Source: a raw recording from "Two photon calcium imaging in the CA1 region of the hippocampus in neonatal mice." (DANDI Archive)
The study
The authors image CA1 in unanaesthetised, head-fixed pups aged 5 to 12 days, in most sessions recording spontaneous movements too, to ask how pyramidal cell and interneuron activity relates to the pup's own movements and whether this changes with age.

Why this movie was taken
It is one of many recordings of spontaneous activity, not chosen for what it shows, and may be uneventful. Wild-type pup, postnatal day 7, pyramidal cell layer. GCaMP6s is virally expressed in both pyramidal cells and interneurons, with no marker to tell them apart; brightening reports calcium rises. One grey panel, 1 µm per pixel (nominal). The excerpt has 216 frames over 59.75 s, about 0.28 s apart, each the average of 3 raw frames. No stimulus was given. Logged long movements: 8.2-27.0 and 40.4-46.2 s; twitches: 0.6, 3.3, 5.4, 7.9, 29.2, 33.8, 37.6, 52.9 and 56.8 s. The authors corrected motion, but movements can still shift the focal plane; bleaching is uncorrected. Edges are trimmed, smoothing is slight, contrast is fixed (gamma 0.8), and the picture may be rotated or mirrored.

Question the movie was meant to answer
Which cells, if any, change in fluorescence, when and where, and does this bear any relation in time to the pup's movements?

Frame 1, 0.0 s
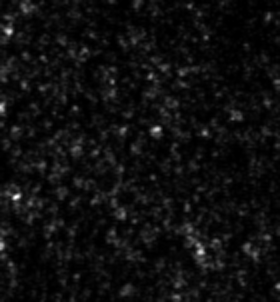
This is the CA1 pyramidal layer of a seven-day-old pup, where closely packed pyramidal cells are mixed with scattered GABAergic interneurons. Both express GCaMP6s: when a neuron fires, calcium enters through voltage-gated channels, binds the sensor and brightens the cell, and the signal outlasts the spikes by a second or more. In other work at this age, CA1 fires in intermittent synchronous bursts, many following twitches, as sensory feedback from the moving limbs reaches the hippocampus through entorhinal cortex. Local inhibition is still maturing, and in the second postnatal week it is thought to begin curbing this drive. The recording asks whether cells here fire around the pup's twitches and longer movements, or independently of them.

At the start the network looks mostly quiet. Most cells sit near resting calcium, giving only a faint, grainy signal, with no sign of a population burst. A few compact bright spots stand out, including one near the middle of the field and others toward its margins. These may be recently active neurons, strongly expressing cells or bright neurites; one frame cannot separate these. The first logged twitch comes at 0.6 s, so this is a brief pre-movement baseline.

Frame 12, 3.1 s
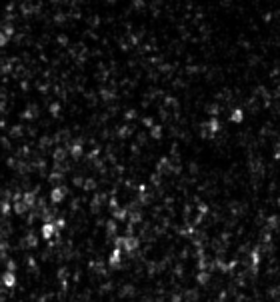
Small sets of CA1 neurons are now firing together, in two waves rather than one population burst. A cell in the right half of the field is already climbing at 0.3 s, before the first twitch. Between 0.6 and 0.8 s about ten scattered somata rise almost at once, including ring-shaped ones left of centre and a second cell beside the first riser; most fade by about 3 s, this second cell sooner than its neighbour. From about 2 s single cells join, and at 3.1 s several lower-left and lower-central neurons rise sharply within one image, just before the twitch logged at 3.3 s. The rings are as expected for GCaMP that fills cytoplasm but is largely excluded from the nucleus.

Early responders dim over one to two seconds while others rise beside them, which fits separate calcium transients better than a shift of the whole focal plane. The first wave straddles the 0.6 s twitch, so part of it began too early to be sensory feedback. The second is much too late for that twitch and too early for the next, so shared network drive is likelier. The central bright cell of the first frame has dimmed, so it was probably already active.

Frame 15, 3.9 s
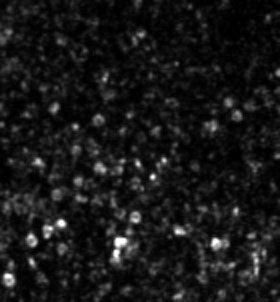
More CA1 neurons join the activity within about half a second of the 3.3 s twitch, making this a broader, looser recruitment than the earlier sequence. Two lower-left cells near the active group are already brighter at 3.3 s. By 3.6 s, new somata have risen beside the bright lower-central cell, in the lower-right part of the field and, more faintly, higher up; several climb further by 3.9 s, including a clear ring-shaped soma. Meanwhile some earlier responders, including two on the left, dim, and many cells stay near baseline.

This lag fits sensory feedback from the twitch, since GCaMP6s takes a few hundred milliseconds to build up after spiking. But firing was already increasing beforehand, so the twitch may have landed on an ongoing network event. A few small spots vanish or appear abruptly, so a slight focal shift may contribute, but the progressive rise of separate somata favours real calcium transients.

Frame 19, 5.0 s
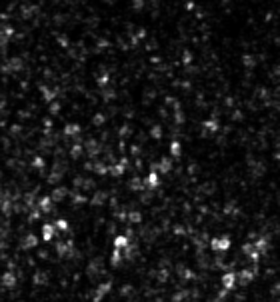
The loose recruitment around the 3.3 s twitch is now giving way to turnover, as some CA1 neurons recover and others begin firing. The ring-shaped lower-central soma, the cell in the lower-left corner and the upper-right pair all dim over this second, fitting calcium clearance and sensor unbinding after spiking stops.

The handover is clearest in two touching lower-right somata: the left one fades while its neighbour climbs to become the brighter by 5.0 s. A ring-shaped cell below them lights up from 4.7 s, another near the centre by 5.0 s. Opposite changes in adjacent cells argue against a focal shift as the main cause.

These late rises come over a second after the twitch and before the next at 5.4 s, so they probably reflect ongoing network drive or independent firing rather than direct sensory feedback. The brightest lower-central cell stays high throughout, suggesting repeated spiking or slow recovery from a large calcium load.

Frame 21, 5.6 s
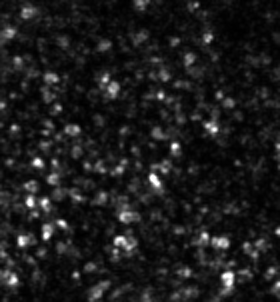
CA1 neurons across the field are recruited together around the 5.4 s twitch, replacing the turnover of the previous second with a broader rise. Recruitment was already picking up at 5.0 s, and much of the surge is in place by 5.3 s: a soma left of the central ring-shaped cell, the left member of a lower-left pair, an upper-left soma and cells along the upper margin have all brightened. By 5.6 s a similar number more are joining, including several lower-left somata and previously quiet cells in the upper half, yet many others stay near baseline.

GCaMP6s would show only the start of any twitch-evoked response so soon, so the early risers suggest shared network drive, perhaps joined by sensory feedback. Each image averages about 0.28 s, which leaves the exact order uncertain. Cells do not change in step, which argues against focus as the main cause: the right member of the lower-left pair fades gradually, as expected of calcium clearance, while its touching neighbour brightens. The bright cell right of centre lengthens as a second bright spot appears against it and persists, so a neighbour or a process of the same cell has probably become active.

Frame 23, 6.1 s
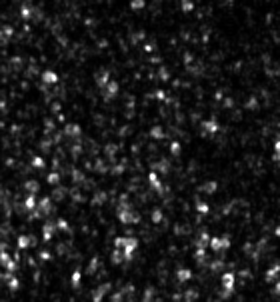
CA1 neurons are still being recruited 0.4 to 0.7 s after the 5.4 s twitch, while others that fired earlier begin to recover. An upper-left soma and a ring-shaped cell right of the bright lower-central pair climb steadily, continuing rises that had begun by 5.3 s. True newcomers appear as well: a compact lower-left cell and neighbours along the left margin rise sharply by 5.8 s and stay bright, and a soma further right appears only at 6.1 s. Meanwhile the upper-central pair and the right-hand upper cell are dimmer by 6.1 s, and the bright lower-central cell is losing signal to its right-hand neighbour. This is the widest recruitment so far, although many cells remain near baseline.

The newcomers have the delay expected of twitch feedback plus GCaMP6s build-up, so they fit a sensory response better than the early risers did. Because the network was already active, continuing internal drive could explain them equally well. Some focal instability persists: one cell right of centre blurs into a star-like outline at 5.8 s and is compact again at 6.1 s, too fast for calcium handling. The steady climbs are more convincing as firing.

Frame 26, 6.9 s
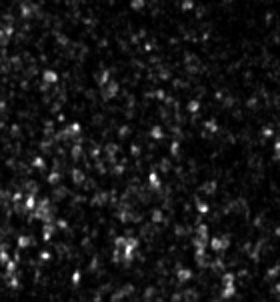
The CA1 network is winding down from the activity around the 5.4 s twitch: most neurons are clearing calcium while a small, scattered set starts firing. Many responders fade gradually, including the upper-left corner cell, the pair right of the lower-centre group and a soma left of that group. This spread-out, graded decline fits spiking that has stopped or slowed and GCaMP6s releasing calcium. The compact lower-left cells and the bright lower-central cell stay high, so they may still be spiking or had larger calcium loads.

Against this decline, a soma left of centre brightens by 6.4 s, and a ring-shaped soma in the upper right and a cell near the right margin climb through 6.9 s. In the lower right, one ring-shaped cell dims as its touching neighbour below rises, a handover that a field-wide focal shift would not readily produce.

These rises begin about a second or more after the twitch, with none logged until 7.9 s, so local network drive or independent firing seems likelier than direct sensory feedback.

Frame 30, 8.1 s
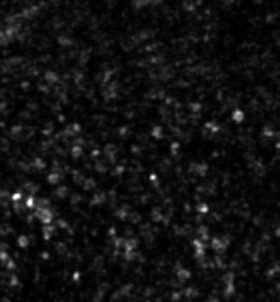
The CA1 network keeps quieting through the gap between twitches, as neurons that fired around 5.4 s and shortly afterward clear their calcium. The upper-left soma, the ring-shaped cell in the upper right that was still rising at 6.9 s, and the compact cell near the lower left all fade stepwise, a graded decline that fits spiking having slowed or stopped.

Two neurons go the other way. A cell near the left margin brightens by 7.2 s and stays high beside its persistently bright neighbour. A round soma right of centre, silent at 7.5 s, appears at 7.8 s and is brighter at 8.1 s. Its rise starts before or right at the 7.9 s twitch, too early for sensory feedback to be the likely trigger; local or movement-related drive is possible. No population response to this twitch is visible yet.

By 8.1 s the upper tissue is streaked by motion just as the long movement begins, so the abrupt dimming there cannot be read as calcium loss.

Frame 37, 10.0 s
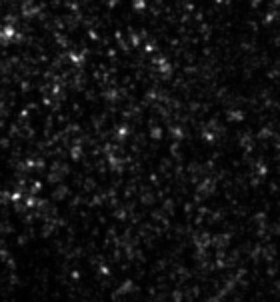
The first two seconds of the long movement bring no broad CA1 recruitment. The lower groups fade after the 7.9 s twitch instead of rising with the delay seen after 5.4 s, so that twitch evoked no clear population response. The round soma right of centre holds through 8.9 s and is much dimmer by 9.4 s, which could be calcium clearance, though the tissue is also moving.

By 9.4 to 10.0 s the imaged plane has probably shifted: ring-shaped somata in the lower field lose their outlines, thin neurite-like processes appear at the lower edge, and several compact or elongated spots emerge together at 10.0 s in the upper left. These may be dendrites or other cells entering focus, so they are weak evidence of firing.

Better candidates for activity are a compact upper-central spot that rises from 8.6 to 8.9 s and persists, and a cell left of centre, faintly visible throughout, that brightens at 10.0 s. The bright left-hand pair remains visible but dims.

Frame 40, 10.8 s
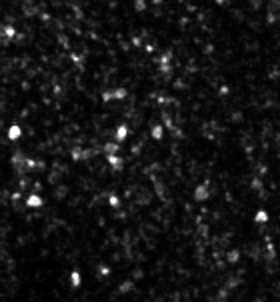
A set of CA1 neurons is now firing close together, about two seconds into the long movement and after its quiet start. The cell left of centre that began brightening at 10.0 s jumps by 10.3 s and stays high. By then the two somata just below it, an upper-central pair, a lower-left soma and cells near the bottom and right margin are also rising. A left-margin soma follows, ring-shaped at 10.6 s and far brighter at 10.8 s, while a compact lower-central cell flares last.

These staggered climbs, sustained among small spots that stay in place, fit spiking-driven calcium entry better than a focal shift alone. The plane does still move, however, so faint processes appearing in the upper field at 10.3 s are weaker evidence. No twitch is logged here; sensory feedback from the continuing movement could drive this partial recruitment, but so could an internally generated network event. Many other cells stay near baseline.

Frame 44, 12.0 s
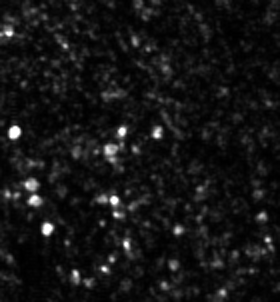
A second group of CA1 neurons, mostly in the lower half of the field, starts firing as parts of the earlier group recover. Three separate somata begin rising in the same image at 11.4 s: a lower-left soma, silent at 11.1 s, that is ring-shaped at first and very bright from 11.7 s, a soma touching the bright lower-left cell, and another in the lower right. Their shared onset suggests a common input, and the steep climbs suggest bursts of spikes. Left of centre, a ring-shaped soma climbs while the cell just below it dims, an opposite change that fits separate calcium transients.

The left-margin and compact lower-central cells stay high, whereas the upper-central pair and right-margin soma fade. Since small lower-field spots also emerge as upper structures weaken, a tilt or shift of focus may contribute.

This is over three seconds into the long movement, with no logged twitch, so continuing sensory feedback or activity spreading within the network are both possible.

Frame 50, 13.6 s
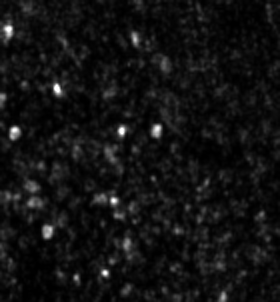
The CA1 neurons of the second group are recovering together, although the pup is still in its long movement. The two lower-left neighbours, the very bright soma below them, the left-margin soma and the ring-shaped cell left of centre all dim by small steps over about 1.5 s. This fits spiking that has stopped or slowed, with calcium being pumped out and GCaMP6s releasing it. The two compact cells near the centre stay bright, and most fading somata keep their place and outline, so a field-wide focal shift is unlikely to be the main cause. Some small lower-field spots fade faster, which could still involve focus.

One new candidate for firing appears: an upper-left cell, barely detectable earlier, emerges at 13.3 s and is very bright by 13.6 s.

Recovery during continued movement suggests that movement alone does not hold these neurons active. Brief bouts of sensory feedback within it, or a self-limiting network event, remain possible.

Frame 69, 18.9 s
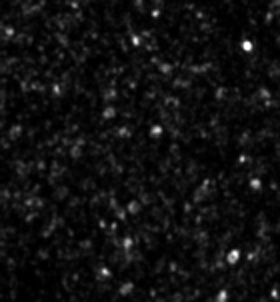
The CA1 network settles into a lull and then recruits a few different neurons, all within the same long movement. The second group finishes its recovery: the very bright lower-left soma, the left-margin soma and the pair above it fade step by step from 13.6 s to near baseline by about 17 s. Such a slow decline fits calcium being cleared after spiking stops, and the lull supports the earlier view that movement alone does not keep these cells firing.

The lull is not complete. The upper-left cell dims to 15.6 s, regains its brightness by 17.0 s and only then fades, probably from renewed spiking. An upper-right cell lights up by 15.3 s, dips at 16.1 s and is brightest from about 18 s. By 18.6 s a ring-shaped lower-right soma has brightened sharply and a right-margin soma stands out by 18.9 s, while the lower left stays dim. The compact lower-central cell reappears abruptly at 17.8 s after fading. Small spots appearing nearby could reflect focal shift, but the ring-shaped soma is a stronger candidate for firing. With no twitch logged, bouts of sensory feedback or local network drive could explain this sparse recruitment.

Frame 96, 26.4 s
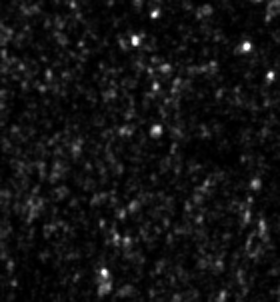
The CA1 network stays sparse to about 22 s and then shows a modest, scattered rise in activity between about 23 and 26 s, late in the long movement. The ring-shaped lower-right soma clears its calcium first: much dimmer by 20.0 s, faint at 21.4 s and lost in background by 22.8 s, as expected for a single transient after spiking stops. The right-hand soma above it stays high until 25.0 s and dims by 26.4 s, suggesting longer or repeated firing. A soma touching the compact lower-central cell emerges at 21.7 s and persists.

The late rise includes a cell near the upper margin that climbs from 22.2 to 22.8 s, two compact cells or neurites left of centre that appear at 23.1 and 23.6 s, the brighter fading stepwise over the next two seconds, and a right-margin cell that jumps at 25.6 s. These courses fit calcium transients, and no twitch is logged. Many accompanying small spots in the lower right come and go while the tissue shifts, near 22.8 and 25.0 s, so the size of the rise is uncertain.

The upper-right and central cells barely change, which could mean continued spiking, strong expression or high resting calcium. Over 18 s of movement, firing has come in limited bouts rather than tracking movement continuously.

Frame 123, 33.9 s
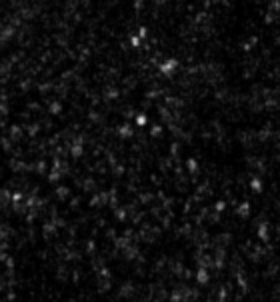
The CA1 network falls into a lull after the long movement ends at 27.0 s, then a few scattered neurons brighten shortly before the 33.8 s twitch. The central cell and the touching lower-central pair dim over several seconds, consistent with calcium clearance as firing slows. A right-hand soma visible at 27.8 s is weaker at 28.9 s and gone by 30.0 s, probably a small separate transient. The upper-right cell, bright for many seconds, also fades unevenly from about 31 to 33.9 s, which fits spiking that slows and stops.

The 29.2 s twitch brings no broad response. Of two left-sided cells bright at 30.0 s, one was already rising at 29.2 s; the other jumps at 29.7 s, a delay that could fit sensory feedback.

A round cell near the centre jumps at 33.3 s, about half a second before the twitch, and stays high, so it fired beforehand. By 33.9 s several lower-right somata and a left-margin cell are also brighter, too soon for GCaMP6s to report much twitch-evoked firing. Motion is certainly present then: three upper cells appear doubled by the same offset, so their companions are not newly active neurons.

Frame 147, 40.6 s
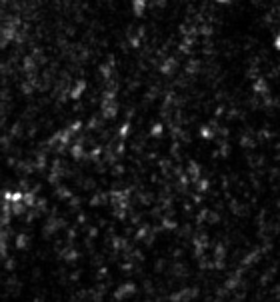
The CA1 network stays in a lull after the 33.8 s twitch, with cells firing singly or in very small sets, until a loose group is recruited as the second long movement begins. The round central cell and lower-right somata dim by 36.1 s instead of spreading into a population response. The left-margin cell brightens by 34.7 s, a delay that could fit sensory feedback, and stays high.

Three compact spots left of centre are bright at 37.2 s, before the 37.6 s twitch, and fade through 39.5 s; they may be separate cells or neurites of one. A few cells in the upper right rise together at 38.4 s, 0.8 s after that twitch, late enough for sensory feedback. An elongated cell left of the centre, faint until then, flares at 38.9 s, stays bright to 39.5 s and dims stepwise; at 1.3 s after the twitch, local drive is likelier.

At 40.3 s, just as the movement starts at 40.4 s, an upper-left soma and others brighten together, and at 40.6 s more join, including a lower-left soma and a spot beside the bright left-margin cell. Motion blurs that image, and focus may contribute. If these are calcium rises, their spiking began too early to be feedback from this movement.

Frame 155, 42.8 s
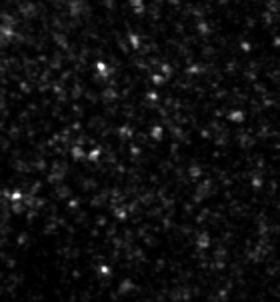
A loose group of CA1 neurons that brightened together as the long movement began is now recovering, while other cells fire one after another. The tissue is sharp again by 40.9 s, and the outlines smeared at movement onset are compact: an upper-left soma, a lower-left soma, a spot beside the bright left-margin cell and a soma right of centre. All fade stepwise, to half or less within about a second, close to the decay of virally expressed GCaMP6s in other work (PMC4177405). Since the bright left-margin cell beside them holds steady, separate calcium transients explain this group better than a focal shift, though fainter outlines nearby may still owe to focus.

A cell left of centre climbs from movement onset, is bright by 41.1 s and stays high. A spot above the central cell, faint at 41.4 s, jumps at 41.7 s, holds to 42.2 s and then decays, which fits a brief burst of spikes. An upper-left cell and a compact lower-central cell climb through 42.5 to 42.8 s, and a right-hand soma appears at 42.2 s.

The group at onset fits shared drive arriving with the movement; the staggered later cells fit movement feedback or local drive. The right-margin cell's abrupt dimming at 42.0 s may be residual motion.

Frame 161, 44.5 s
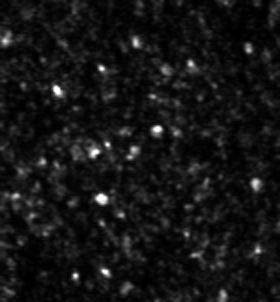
Another small set of CA1 neurons starts firing three to four seconds into the long movement, while cells active earlier recover. An upper-right cell that had been dark climbs from 42.8 to 43.6 s and then fades, and a right-hand soma below it rises more slowly, is bright by 43.4 s and stays so. An upper-left soma emerges at 43.6 s and climbs steeply to 44.2 s. The central cell and a smaller cell to its lower left brighten from 43.9 s. A soma below them, undetectable at 43.9 s, is very bright at 44.2 s and stays so, suggesting a strong burst of spikes. The upper-left cell that rose at 42.8 s, meanwhile, dims stepwise as calcium clears. The round right-hand soma seen at 42.8 s loses most of its signal by 43.4 s, either a brief transient or a passage through focus.

The first long movement also recruited cells after about two to three seconds, but this one had already recruited a group at its onset, so the two do not share a fixed delay. Bouts of movement feedback or local network drive both remain possible. Several spots new at 44.5 s need to persist before counting as firing.

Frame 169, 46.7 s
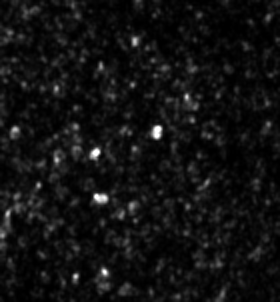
CA1 recruitment continues to its height in this long movement at about 45.3 to 45.6 s, then recedes before and through the movement's end at 46.2 s. Two compact cells near the lower margin rise from 44.5 and 44.7 s, peak near 45.0 s and fade. A left-margin soma is first faintly visible at 45.3 s, becomes a bright ring by 45.6 to 45.9 s, then dims gradually, which fits a short burst of spikes followed by calcium clearance. A compact cell above the left-of-centre group rises and fades over the same period, and a ring-shaped soma nearby emerges by 45.9 s and persists. The upper-left soma that peaked around 44.2 s dims stepwise. The rise is spread over many scattered cells with different onsets, not one synchronous burst.

The central cell and the very bright soma below the left-of-centre group each become two-lobed. The lobes lie in different directions, so a single motion offset cannot explain both; touching neighbours may have become active or entered focus. Several upper spots new at 44.5 s fade within a second, so they remain poor evidence of firing.

The new rises precede the movement's end, so stopping did not trigger them. Movement feedback or local drive remains possible.

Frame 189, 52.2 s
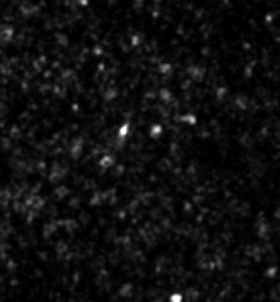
The CA1 network enters another lull after the long movement, then a few neurons fire separately before the 52.9 s twitch. The two-lobed soma loses most of its signal by 48.6 s; the left-of-centre cell fades more slowly, reaching half only at about 49 s, as expected when spiking stops and calcium is cleared from a larger or longer load. The central cell declines much more gradually, so it probably keeps spiking or clears a larger load. A similar quiet period followed the first long movement.

Against this decline, a cell right of the central one appears at 47.0 s, strengthens again from 48.4 to 48.9 s, stays bright to 49.7 s and dims by 51.4 s, probably from two bouts of spiking. A bottom-margin soma, rising at 51.1 s, is very bright from 51.4 s, suggesting strong firing. At 51.7 s a faint elongated cell left of centre flares, tapering into what may be its dendrites, and a ring-shaped soma appears below it in the same image; both persist to 52.2 s.

These latest rises come about five seconds after movement ended and before the next twitch, favouring local drive over sensory feedback, though the newest two must persist longer to exclude a focal shift.

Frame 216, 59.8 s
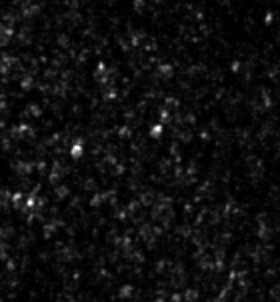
CA1 neurons keep firing in small, shifting groups to the end, and neither twitch evokes a population burst. The elongated cell and the ring-shaped soma below it both fade stepwise after 52.2 s, supporting real transients.

After the 52.9 s twitch a soma left of centre is only faint from 53.4 to 54.2 s and becomes bright at 54.5 to 54.7 s, while the cell right of centre strengthens from 54.2 s. More than a second after the twitch is too slow for direct sensory feedback to be the likely cause. A lower-left pair, a soma below it and two lower-right spots switch on within half a second, between 55.6 and 56.1 s and before the 56.8 s twitch. They rise so close together that shared local drive is likely; all but the left member of the pair then mostly fade.

The upper-right corner cell is still dim at 57.0 s, jumps at 57.2 s, about 0.4 s after the last twitch, and stays high at 58.4 s, so its timing fits a twitch response, though one cell is no proof. The central cell recovers gradually, probably from renewed spiking.

Across the minute, the broadest recruitment surrounded the 3.3 and 5.4 s twitches, but activity preceded both and later twitches gave no consistent response, so twitch coupling here is loose at most.

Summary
CA1 neurons in this day-7 pup fire in brief, partial and shifting groups. Spiking admits calcium and brightens GCaMP6s, and cells then dim over one to several seconds as calcium is cleared. Firing began in scattered cells at 0.3 to 0.8 s, around the first twitch, spread in a second wave at 3.1 s, and grew around the 3.3 s twitch to its broadest around the 5.4 s twitch (5.3-6.4 s), when many somata were bright but others stayed near baseline. The network then quieted. About two seconds into the first long movement a smaller set fired (10.0-12.0 s), mostly in the lower and left field; it recovered by about 17 s while the pup was still moving, and a modest scattered rise followed at 23-26 s. After a lull with few transients, a loose group brightened as the second long movement began (40.3-40.9 s) and another three to five seconds later (44.2-45.6 s), followed by another lull and small groups to the end. A central cell was bright for much of the movie, perhaps from repeated spiking or strong expression. Excitatory drive and local inhibition probably shape these patterns, but neither was measured.

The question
Partly answered. Many separate somata clearly change in fluorescence; the best examples are the broad recruitment at 5.3-6.1 s and the lower-left and left-margin cells at 10.6-12.0 s, which fade from 12.0 to 17 s. Their relation to movement is loose. Counting separate brightenings, rises 0.3 to 0.9 s after a twitch were nearly twice as common as expected by chance, but this came from the first three twitches, when activity was already increasing; the six later twitches showed no excess. In rat pups, limb stimulation evokes hippocampal sharp waves after about 0.2 s (PMC10217913), so such a delay is plausible for sensory feedback. Long movements contained bouts of firing, not sustained activity, and only the second had a group at its onset. Motion at 8.1, 9.4-10.0, 33.9 and 40.6 s confounds brightness just when movement matters. One minute cannot separate coupling from coincidence; in another recording from this pup, several twitches were followed by clear rises.

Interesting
1. The broadest recruitment came in the first seven seconds, although twitches continued. The network may pass through states that favour or block recruitment, such as sleep and wake or recovery after a burst. Low confidence, from one episode. Longer recordings with muscle activity and hippocampal field potentials, aligned to many twitches, would test this.

2. Several groups rose just before or with a movement (3.1, 5.3 and 40.3 s), too early for feedback from it, and others two to five seconds into long movements. Shared drive to movement and hippocampus, or movement during an already active state, could explain the first; slow recruitment followed by self-limitation the second. Low confidence, from few events and 0.28 s images. Comparing onsets with shuffled times at full frame rate, and reducing interneuron activity, would test it.

3. Three separate lower-field somata began rising in the same image at 11.4 s, whereas touching lower-right cells traded activity at 5.0 and 6.9 s. Cells may share inputs in some places and be driven separately in others. Moderate confidence in the changes, low in the cause. Volumetric imaging with an interneuron marker and a calcium-insensitive reference, plus correlation-distance analysis, would test it.

